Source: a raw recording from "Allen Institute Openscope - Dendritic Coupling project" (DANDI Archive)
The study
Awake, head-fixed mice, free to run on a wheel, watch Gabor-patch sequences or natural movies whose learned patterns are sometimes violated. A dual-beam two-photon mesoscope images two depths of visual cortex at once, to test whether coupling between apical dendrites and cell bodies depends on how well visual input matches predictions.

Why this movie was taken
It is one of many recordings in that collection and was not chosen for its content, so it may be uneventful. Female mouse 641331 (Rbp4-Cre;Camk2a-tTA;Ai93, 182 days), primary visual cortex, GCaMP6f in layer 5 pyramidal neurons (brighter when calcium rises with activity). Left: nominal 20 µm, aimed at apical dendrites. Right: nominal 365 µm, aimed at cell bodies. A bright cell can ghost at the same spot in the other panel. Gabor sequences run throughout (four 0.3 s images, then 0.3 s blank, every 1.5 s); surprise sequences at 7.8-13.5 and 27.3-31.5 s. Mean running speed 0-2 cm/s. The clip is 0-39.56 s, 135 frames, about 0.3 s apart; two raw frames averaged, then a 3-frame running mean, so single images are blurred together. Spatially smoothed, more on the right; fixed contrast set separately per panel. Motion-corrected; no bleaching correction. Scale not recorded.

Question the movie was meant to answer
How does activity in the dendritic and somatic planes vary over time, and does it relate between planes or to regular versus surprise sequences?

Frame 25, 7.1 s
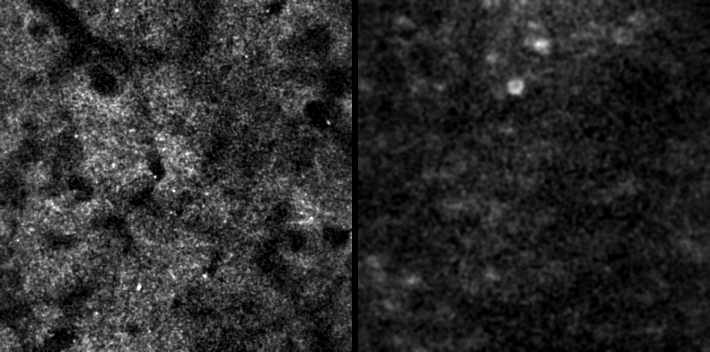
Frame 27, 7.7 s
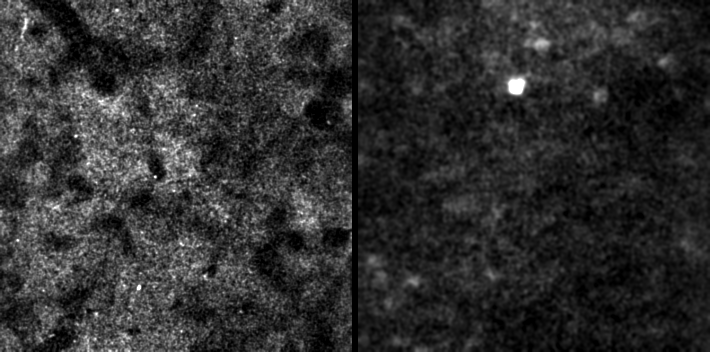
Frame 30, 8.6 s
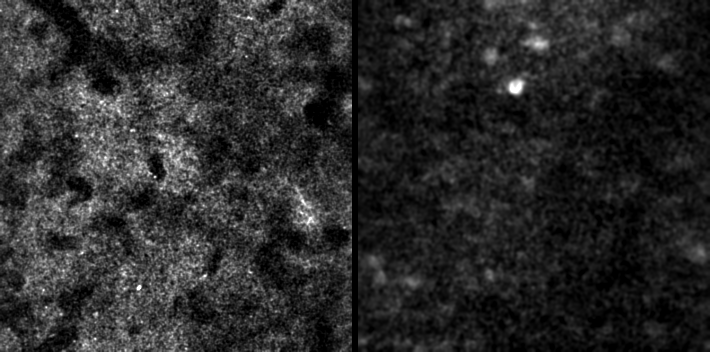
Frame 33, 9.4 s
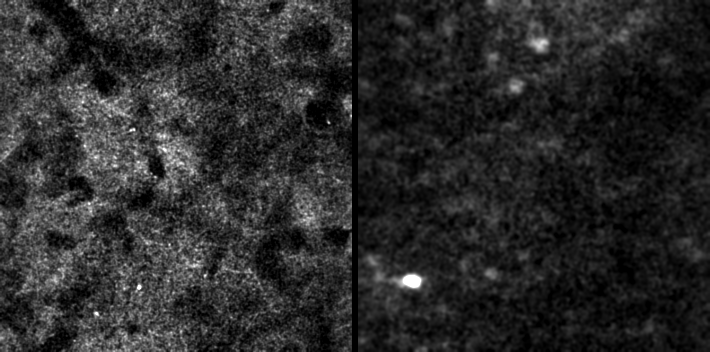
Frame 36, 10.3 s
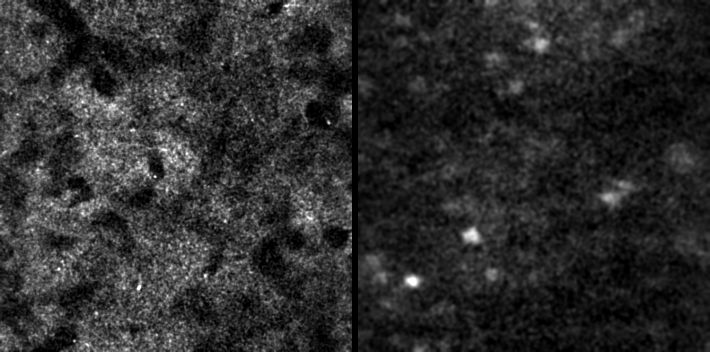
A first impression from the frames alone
One thin dendrite lights at all three strong bursts of one soma and is otherwise dim: a candidate tuft-soma pair. Seen: the process brightens near 7.7, 13.3-13.6 and 18.0-18.3 s. Each main rise falls within about one frame interval of the ring-shaped soma's, and at 18 s the process is almost alone in an unchanged mesh. It stays dark during the upper neuron's long burst from 35.7 s and when the lower-right soma fires alone near 23.0 s. Known: layer 5 somatic and tuft calcium are often coupled during strong firing. Inference: the process is part of this cell's tuft, or of a cell that fires with it. Lateral separation rules out a simple same-position ghost. Three events are few, and it brightens weakly at 39.0 s while the soma is silent.

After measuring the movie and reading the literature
Surface branch lights with one deep cell's bursts
In one 40-second recording, a thin nerve-cell branch near the brain surface lit up at all three strong bursts of one deep cell body and at no other clear time, but in the only re-test, 16 days earlier, its expected place stayed dark during that cell's one strong burst and lit weakly about two seconds later, so the two are not shown to be one cell.

Layer 5 pyramidal neurons send an apical dendrite to the cortical surface. Both ends were imaged at once here, and the first reader proposed that one superficial branch and one deep soma are a pair.

The only available re-test came out against that. The same field was recorded 16 days earlier and both planes re-register. The matched soma bursts strongly near 11 s, and the branch's expected place shows nothing, although the same template search finds all three events in the main movie. The template's best match in that movie is a weak one at 13.9 s, 1 px from the predicted place, while the soma is decaying with no new rise. The test is weak: one burst, a faint signal, and planes that shifted relative to each other by 22 px. The two stronger tests, a z-stack trace and the whole session, could not be run.

The observation itself holds. A thin process beside the upper-left vessel brightens at 7.7, 13.9 and 18.3 s, and nowhere else above 3 MAD. The ring-shaped soma has its three strong bursts then: 3 of 3 both ways, within one frame. Correlation with soma drive is 0.77-0.82, against at most 0.35 for shifted traces. A search of the whole plane for pixels bright at all three times returns this line, 51 pixels, against 4 in random triplets and 6 in triplets of other somata's real onsets. Motion is at most 0.3 px, and the soma's true ghost lies at its own position. The running mean blurs timing but cannot create this match.

Two things complicate the pairing. Another soma at (240,95) fires at two of the three times, and the lower part of the process follows both cells equally. The lit shape at 18 s also differs. The upper part does prefer the ring soma, lighting at 18 s when the other is silent and staying dark at 23.0 s when that one fires.

I put the ring soma's own tuft at about 35% and a co-firing cell's dendrite at about 45%. Seen is a coincidence in one clip; continuity, direction and cause are untested.

The biology would be ordinary either way. Francioni et al. (PMC6974354) showed in V1 layer 5 that tuft transients nearly always accompany somatic ones, while about 40% of somatic events, mostly small, are not detected in the tuft. No paper on this dandiset was found. What remains is one candidate pair for the study's coupling analysis, with a competitor soma and a negative re-test attached.

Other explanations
1. Dendrite of another cell, in or out of view, that fired with the ring soma in this clip (about 45%). For: the failed re-test; the broad brightening at 13.3 s; in rec_15984286 several other somata rise near 13.9 s. Against: 18 s is sparse, and no other measured soma fits all three events.
2. Two overlapping processes, the lower one from soma (240,95) (about 15% as the full account). For: lower part shared, best remote patch of that soma at (16,49), shape change at 18 s. Against: upper part is mainly ring (beta 0.70 vs 0.21), and the lower part still rises 16.9 (MAD 6.5) at 18.3 s. In rec_15984286 the place matching that soma fires at 7.7 s with no process event.
3. Axon rather than dendrite (about 3%): not excluded by the images.
4. Same-position crosstalk (about 1%): the soma's ghost is at its own position (r 0.62), and the deep plane under the process does not follow it (r 0.16).
5. Motion, noise or processing (about 1%): shifts at most 0.3 px, conjunction far above controls. The 3-frame mean broadens events and hides order, but it acts equally on the shifted controls and does not mix the panels; a small focus change could alter the 18 s shape.

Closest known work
Nearest opened: PMC6974354 (Francioni 2019, passages), semi-simultaneous soma, trunk and tuft imaging in awake mouse V1 layer 5. Same: tuft and somatic transients coincide; about 39-40% of somatic events, mainly small, are not detected in the tuft; 98.6% of dendritic events pair with somatic ones. Differs: sparse labelling, reconstructed neurons, many events; here labelling is dense, identity untraced, three events. New here: only one candidate pair in this dataset, not a new phenomenon.
Beaulieu-Laroche 2019, read only as cited there: 83.9% of dendritic and 73.4% of somatic events paired.
PMC10860604 (opened in passages): similar pattern-violation task, no same-cell pairs.
PMC10192216 (opened in passages): data descriptor of that earlier set.
PMC13537764 (not opened, search result only): layer 5 tufts and somata in frontal cortex.

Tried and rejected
Motion as the cause of the 18 s shape: registering the movie left it unchanged.
Sibling branches: whole-plane search found none beyond this line.
Re-test in rec_15984286: no response at the burst; whole-plane best r 0.60, within the shift range 0.57-0.72. My first report called the site simply dark and omitted its own trace peaks there at 13.9 s (z 5.5) and 15.4 s (z 3.6); the 15.4 s one is off-place and diffuse. The search does find other processes lit at frame 44 (components up to 100 px), so dendrites are detectable in that movie.
Five-movie scan: not used as replication; somata uncurated and only 12 shifts each.
Surprise link: bursts fall just before surprise onset, at its end and in regular sequences; three events cannot test it.

